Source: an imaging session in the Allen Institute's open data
# A resting visual cortex that pulses for gratings and falls quiet for fast motion

A drifting grating is supposed to switch visual cortex on. In this mouse, sitting almost motionless, gratings mostly left it less active than the brief grey screens between them, in two different ways.

The first was a rhythm. A grating, even a very faint one, often set nearly every neuron pulsing together about four times a second. The stimulus set the pace, and the pulsing all but vanished when the mouse moved. The second was a steady suppression, brought on by fast motion, that reached every depth but not equally. One thin sheet of cortex held many neurons that fired hard for fast gratings, while just 38 µm below it almost nine neurons in ten were suppressed. Few cells were strongly excited at once, yet the population reported the direction of motion almost without error.

## The circuit and the experiment

Primary visual cortex receives the eye's signals through the thalamus. In the standard account they arrive mainly in layer 4, pass up to layers 2 and 3, and leave for distant targets through layer 5. Inhibitory neurons act at every step. The cortex also feeds back to the thalamus, forming a loop that can oscillate.

This session followed 3,422 neurons for 63 minutes in a female mouse nearly eight months old. They lay in one column 400 µm wide, in eight planes at nominal depths of 48 to 323 µm, each imaged 10.7 times a second. The fast calcium indicator jGCaMP8s was tethered to ribosomes, which concentrates it in cell bodies. The genetic driver, Snap25, labels excitatory and inhibitory neurons alike, so the two cannot be told apart here. Activity is given as ΔF/F, the percentage change in a cell's fluorescence.

The mouse had no task. It saw 1,092 gratings moving in eight directions, each for two seconds with one second of grey between. Some blocks varied contrast from 5 to 80% at a drift rate of 1 Hz. Others varied drift rate from 1 to 15 Hz at 80% contrast. Twenty-eight blank trials were mixed in, and six minutes of grey divided the session. The wheel moved faster than 1 cm/s only 4% of the time, so this is a portrait of cortex at rest, whether alert or drowsy. The logged stimulus times ran one second behind the responses and are shifted to match, which makes differences in latency more trustworthy than absolute values.

## Gratings make the whole column pulse

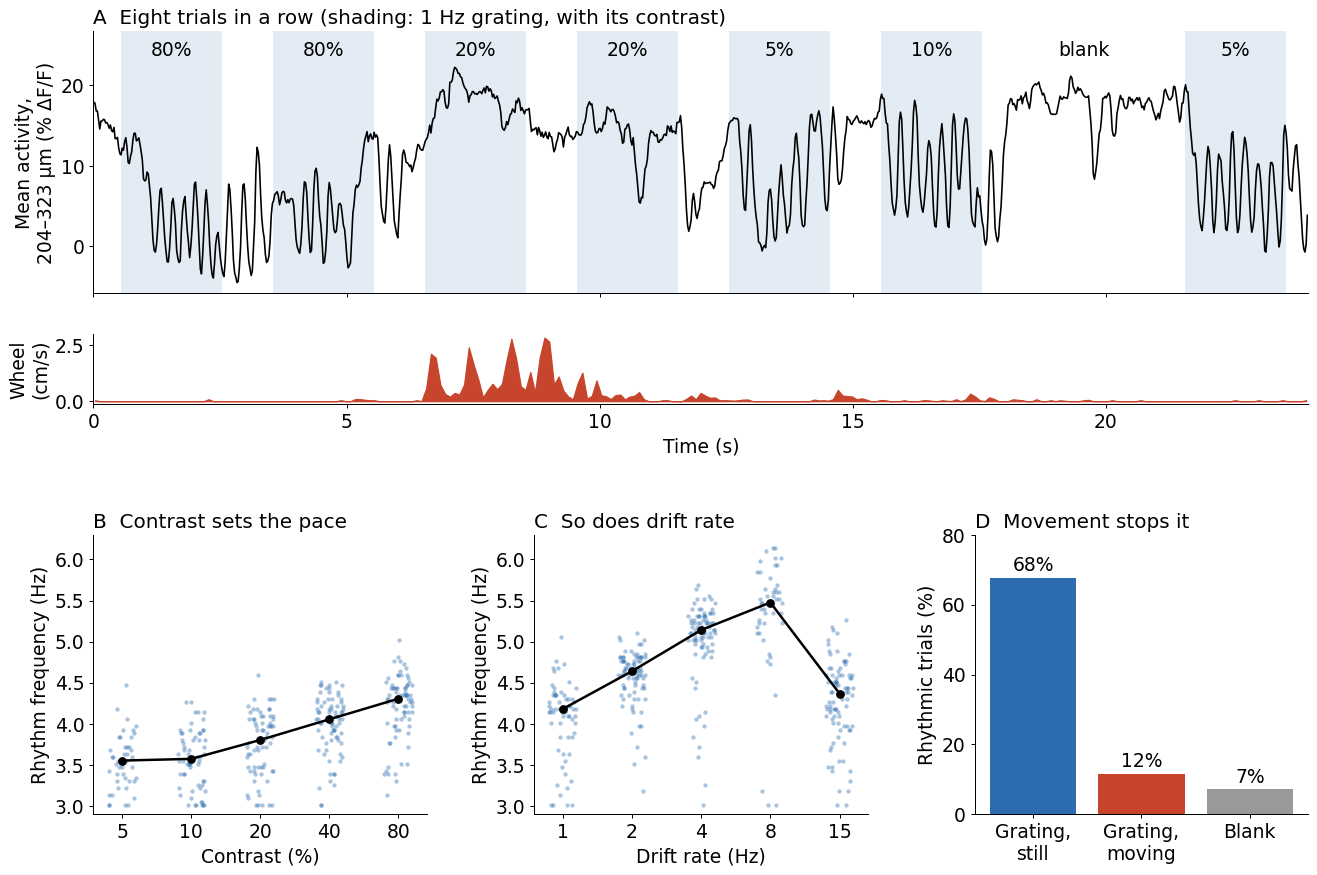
On 64% of grating trials the column oscillated at a few cycles per second, more strongly than it did in 95% of the long grey period. Only 2 of the 28 blank trials did so. Little was needed to start it: a grating of 5% contrast succeeded 41% of the time, and the same slow grating at 80% succeeded 72% of the time. Direction mattered too. One axis of motion, nominally up and down, produced the rhythm on 85% of trials, against 57% for the other directions.

Nearly every neuron took part. In all, 92% kept time with the rhythm in the other planes, and none of these ran in opposite phase. The swing was largest at 242 and 281 µm and smallest near the surface. In the deep planes the rhythm consisted of gaps in activity. At 281 µm its crests reached 14% ΔF/F, about the 13% that the same cells averaged on trials without it, and its troughs fell to −2%.

The rhythm was rare during even small movements. On the 78 trials when the wheel averaged more than 0.5 cm/s, 12% were rhythmic, against 68% of the rest. In panel A it disappears for two trials during a few seconds of fidgeting.

Breathing or brain motion could shake an image at these frequencies, but the rhythm behaved like neural activity. Its first beats were timed by grating onset. Neurons that favoured strong gratings pulsed about three times as much for their preferred direction as for the perpendicular one. And 70% of neurons still kept time after all the glow from surrounding tissue was subtracted.

Other work has described visually evoked 3–5 Hz oscillations that make mouse cortical neurons less responsive, though in aroused and quiet animals alike (Einstein et al., 2017), and has tied this alpha-like rhythm to the loop between thalamus and cortex (Nestvogel and McCormick, 2022). That loop is a likely source here, with the arousal that accompanies movement switching it into steady firing. Familiar stimuli also promote such oscillations, which a model of cortical circuits can reproduce (Gao et al., 2021). Here the rhythm appeared within the first minute of gratings and was about equally common in both halves. It could reflect unknown earlier experience, or a quirk of this mouse or transgenic line.

## The stimulus sets the pace

The rhythm had no single frequency. As contrast rose from 5 to 80%, its median rose from 3.6 to 4.3 Hz (panel B). Faster drift pushed it further: 4.2 Hz for gratings drifting at 1 Hz, 4.6 at 2 Hz, 5.1 at 4 Hz and 5.5 at 8 Hz, where only about 40% of trials were rhythmic. At 15 Hz it fell back to about 4.4 (panel C). The two halves of the session agreed to within 0.3 Hz for every contrast and drift rate.

The cortex was therefore not copying the passing stripes. An eightfold change in drift rate sped the rhythm by only about 30%, and a 4 Hz grating, which should have been the easiest to lock to, produced a 5.1 Hz rhythm. When a strong slow grating disappeared, the column rang on briefly at a slower 3.4 Hz or so.

This suggests a circuit with its own beat, which quickens as its input is turned up. A plausible mechanism is that stronger retinal drive brings thalamic neurons out of each pause sooner and so shortens the cycle. The slowing at 15 Hz would follow if the retina and thalamus respond less well at that rate. Both ideas are guesses, since the thalamus was not recorded.

## One thin sheet behaves like the input layer

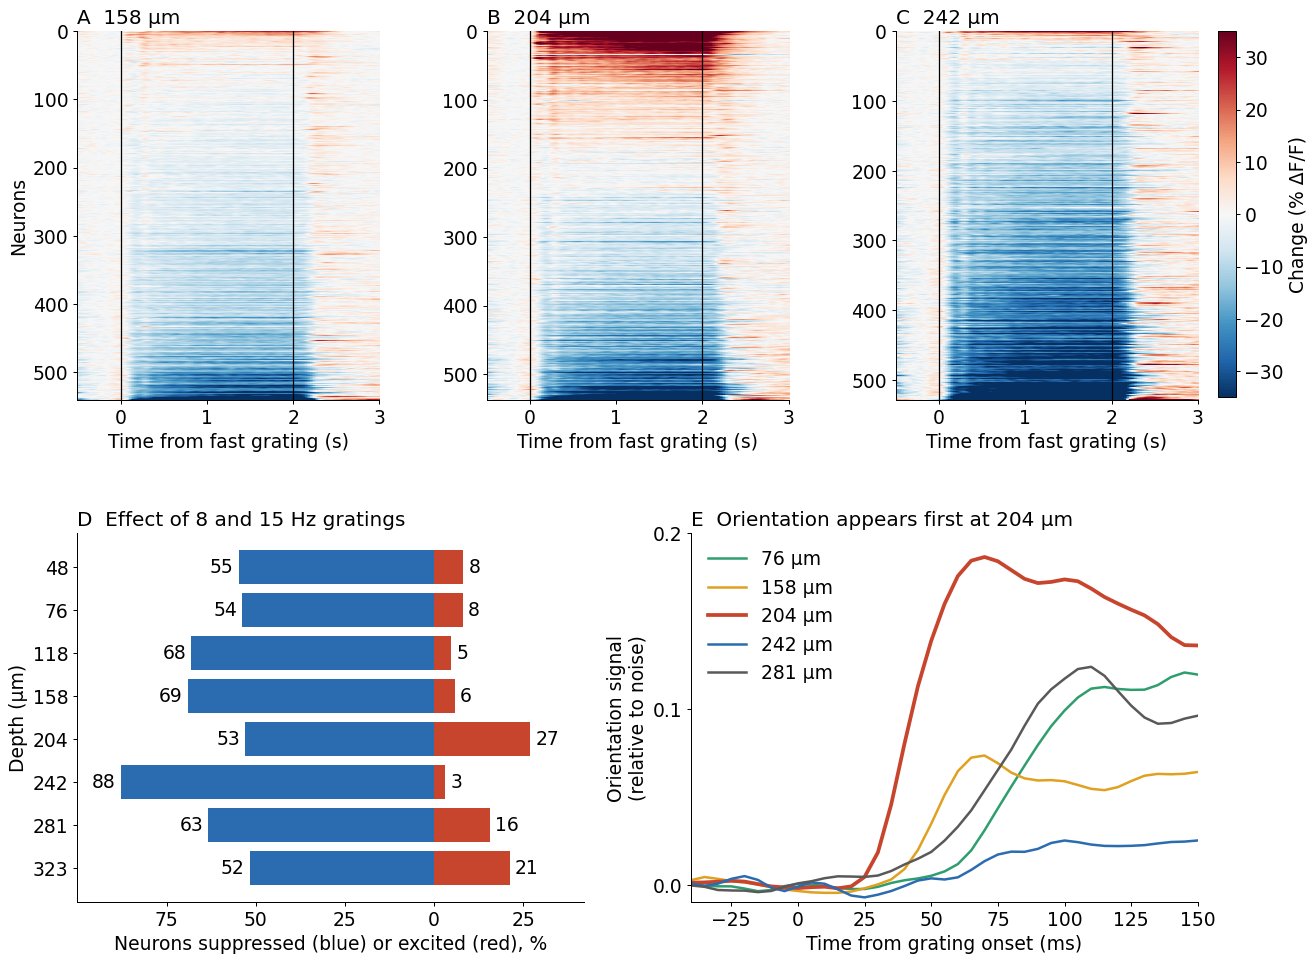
The neurons at 204 µm differed from those above and below in several ways. They were the first to signal a grating's orientation (panel E). Their signal reached half its early size about 45 ms after onset. It came later toward the surface, at about 50 ms at 158 µm, 60 ms at 118 µm, 80 ms at 76 µm and 90 ms in the top plane. The two deepest planes followed at 70 to 75 ms. The rhythm's beats also came first at 204 µm, on average 8 ms ahead of 281 µm and 18 ms ahead of the top two planes.

These neurons also favoured speed. Among strongly driven cells, 56% at this depth preferred 8 or 15 Hz, compared with 7% at 118 µm, 14% at 242 µm and a quarter to a third at 158, 281 and 323 µm. Roughly one neuron in ten at 204 µm clearly followed the individual stripes of an 8 Hz grating, against one in two hundred elsewhere. A hundred neurons from this sheet identified the direction of a fast grating on virtually every trial, whereas a hundred managed about 85% in the neighbouring planes and 56% at 76 µm.

Early, fast responses are what direct thalamic input should produce. The cell bodies here were also narrowly the smallest, 10.4 µm across against about 10.7 µm in the neighbouring planes and 12.0 to 12.4 µm in the two deepest. The natural reading is that this sheet lies in layer 4, with the large cells of layer 5 beginning by 281 µm. The plane between could belong to either. But 204 µm is much shallower than layer 4 usually lies. The cortex may be thin or compressed under the window, or the nominal depths may be too small. The layer names remain an inference from physiology and cell size.

## Fast motion suppresses every depth, most of all just below that sheet

Gratings at 8 and 15 Hz, averaged over directions, excited 27% of neurons at 204 µm, but only 6% in the plane above and 3% in the plane below. Relative to the preceding grey, they suppressed more than half the neurons at every depth: 53% at 204 µm itself, 69% just above and 88% just below (panels A to D above). Each neuron's response was stable: the cells in the colour maps are ordered by one block of trials and shown for another, and the two blocks correlate at 0.95.

The sheet at 242 µm came close to shutting down. Its firing, as inferred from calcium, dropped to 13% of that on blank trials. The fall was half complete in about 120 ms, was nearly the same for all eight directions, and was half reversed about 180 ms after the grating ended. Deeper still, excitation reappeared in 16 to 21% of neurons, but it built slowly. These cells needed 0.7 to 0.9 seconds to reach half their final response, against 0.2 seconds at 204 µm.

How much counts as suppression depends on the reference. Compared with blank trials, 44% of all neurons and 72% of those at 242 µm were suppressed. Grey itself was not a fixed state: during the six-minute pause, neurons were only about 60% as active as in the brief blanks among gratings. Against that lower level, fast gratings still cut firing by about three quarters at 242 µm and by half at 158 µm, but left the averages at 76 and 204 µm about unchanged.

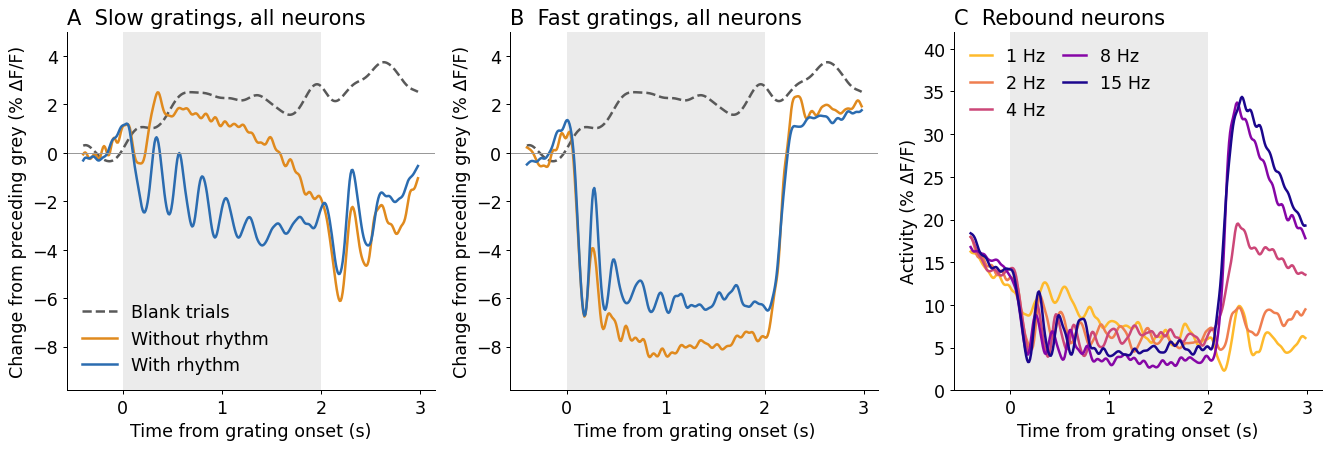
This suppression did not need the rhythm. Fast gratings lowered the column's mean activity by 5.9% ΔF/F with it and 7.4% without (panel B). Strong slow gratings lowered it by 2.5% on rhythmic trials, whereas it rose by 0.6% on the others (panel A) and by 2.1% when the mouse moved. Those rises were not net excitation, because activity also climbed about 2% on blank trials, probably still recovering from the previous grating. Suppression by slow gratings thus belonged largely to the resting, pulsing state.

One possible cause is inhibition recruited by the input layer. In mouse somatosensory cortex, layer 4 suppresses layer 5 through fast-spiking inhibitory neurons (Pluta et al., 2015). Inhibitory cells that pool many differently tuned inputs would explain why direction hardly mattered. But this session shows no such link. The fast cells at 204 µm rose and the sheet below fell as drift rate increased, yet at any one rate the directions that best drove the former did not most suppress the latter. On repeats of the same grating the two groups rose and fell together, correlating at +0.32. The deeper sheet may instead be losing some excitatory input.

## A tenth of the neurons fire when fast motion stops

When a fast grating gave way to grey, 368 neurons, or 11%, overshot their ordinary grey-screen activity. They occurred at every depth and were commonest at 118 and 158 µm, where they made up 14 to 15% of cells. Four in five had been suppressed while the grating was on. Their rebound was half grown about 170 ms after it ended, peaked near 330 ms, and had not finished when the next grating arrived.

The rebound grew with the speed of the vanished stimulus, levelling off at 8 Hz (panel C). Neurons picked out in one block reached, in the other block, 7% ΔF/F after a 1 Hz grating, 18% after 4 Hz and 31% after 15 Hz, against about 13% on blank trials. So the same grey screen evoked quite different activity depending on the preceding two seconds.

This did not look like a motion aftereffect, in which cells should fire after motion opposite to their preferred direction. Only 31% of rebounds depended clearly on direction. Of those 115 neurons, 17 rebounded most after the opposite direction and 24 after the preferred one, where chance gives about 14 each.

Release from inhibition is the simplest explanation, perhaps helped by membrane currents that prime a neuron to fire after being held down. Yet these cells were held almost as low by 4 Hz gratings as by 15 Hz, and rebounded much less. Calcium cannot show how far below threshold a cell has been pushed, so deeper inhibition and an offset signal from the thalamus both remain possible.

## Raising contrast changes which neurons respond

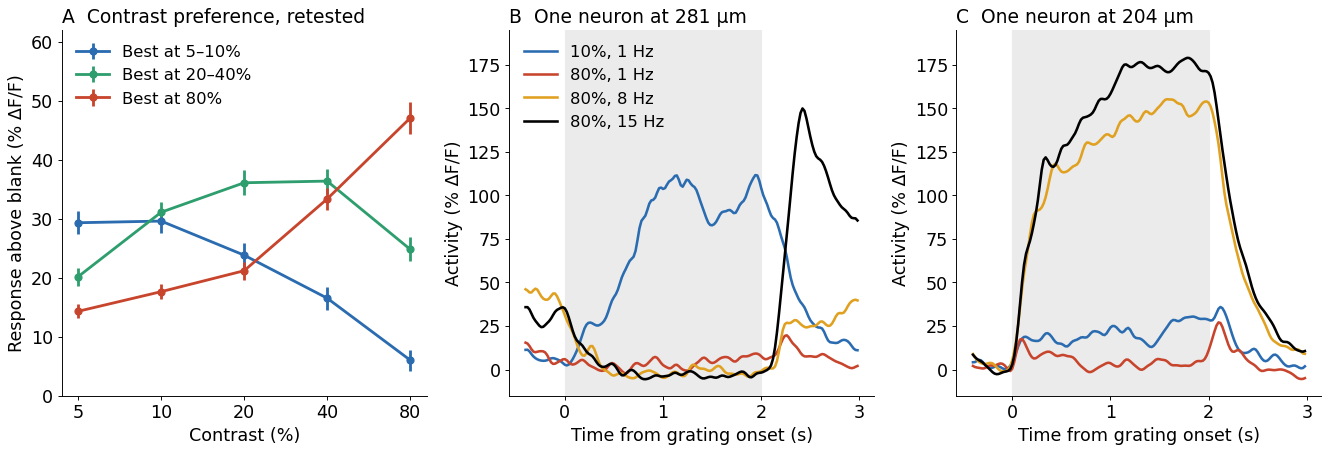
Higher contrast did not produce more activity overall. At 80% contrast, inferred firing across the column was 60% of that on blank trials, about the level of the long grey pause. Instead, contrast passed the response from one group of neurons to another.

About 670 neurons were strongly driven by slow gratings, and they split into rough thirds, peaking at 5–10%, 20–40% or 80% contrast. The preferences held in a separate block of trials (panel A). Neurons that favoured faint gratings gave 30% ΔF/F at 10% contrast and only 6% at 80%. Those that favoured strong gratings climbed from 14% at the lowest contrast to 47% at the highest. The faint-grating cells were tuned for direction, and they kept their preference on trials without the rhythm, so they were neither simply grey-loving cells nor a by-product of the pulsing.

Millman et al. (2020) found that inhibitory VIP neurons respond at low contrast, whereas somatostatin neurons, which inhibit excitatory cells, respond at high contrast. Growing somatostatin inhibition could therefore shut off the most sensitive cells as contrast rises. That study found low-contrast preference in layers 2 to 4 but hardly any deeper. Here it did not fade with depth: 18% of responsive neurons in the upper four planes clearly preferred 10–20% contrast to 80%, as did 19% in the lowest three. This column may differ, or its lowest planes may not be layer 5.

## A sparse code that survives the pulsing

Almost every neuron, 97%, varied with the stimulus in some way, but few were strongly excited at any one time. A given slow, high-contrast grating raised only about 3.5% of neurons by more than 25% ΔF/F on average. The best-driven twentieth rose by 35%, while all the others together fell by 4%.

Large calcium events, probably bursts of spikes, were brief and infrequent. The median neuron produced 2.8 a minute, each about 70% ΔF/F in height and half a second wide. The middle 80% of neurons ranged from 0.4 to 7.2 a minute, and the busiest tenth supplied only 27% of all events. Sparseness thus came mainly from many neurons taking turns, as expected when narrowly tuned excitation meets broad inhibition.

The resulting code was very reliable. From the whole population, the direction of a single 5% contrast grating could be read correctly on 98% of held-out trials, where chance is 12.5%. Removing the most strongly driven fifth of neurons barely changed this. Stronger gratings were read essentially perfectly. A hundred random neurons identified the faintest gratings on 77% of rhythmic trials and 86% of the others, partly because the rhythm favoured directions that were harder to read. Whether the mouse perceived them is unknown.

A few neurons took the column's tendencies to extremes. One at 281 µm averaged 78% ΔF/F for a 10% contrast grating and only 4% at high contrast. It stayed silent through a 15 Hz grating and then averaged 117% just after it ended, against only 27% after 8 Hz (panel B). One at 204 µm all but ignored strong slow gratings and held about 150% for the fastest (panel C). One at 242 µm was the column's strongest reporter of stopping, reaching nearly 200% after fast gratings and responding on at least nine trials in ten. These cells were chosen for being extreme, and their types are unknown.

## What this column suggests

In this one mouse on one day, the response to a grating depended on depth at a scale of 40 µm and on movements too small to count as walking. An average over depths would have hidden the fast sheet among its suppressed neighbours, and an average over trials would have blurred most of the rhythm away.

The working picture is that the thalamus delivers fast, tuned signals to one thin layer, that inhibition limits how far they spread, and that at rest the loop with the thalamus chops the result into beats whose pace follows the input. The timings, fractions and frequencies are measured. The wiring behind them is inferred, and testing it would take identified cell types and a recording from the thalamus.

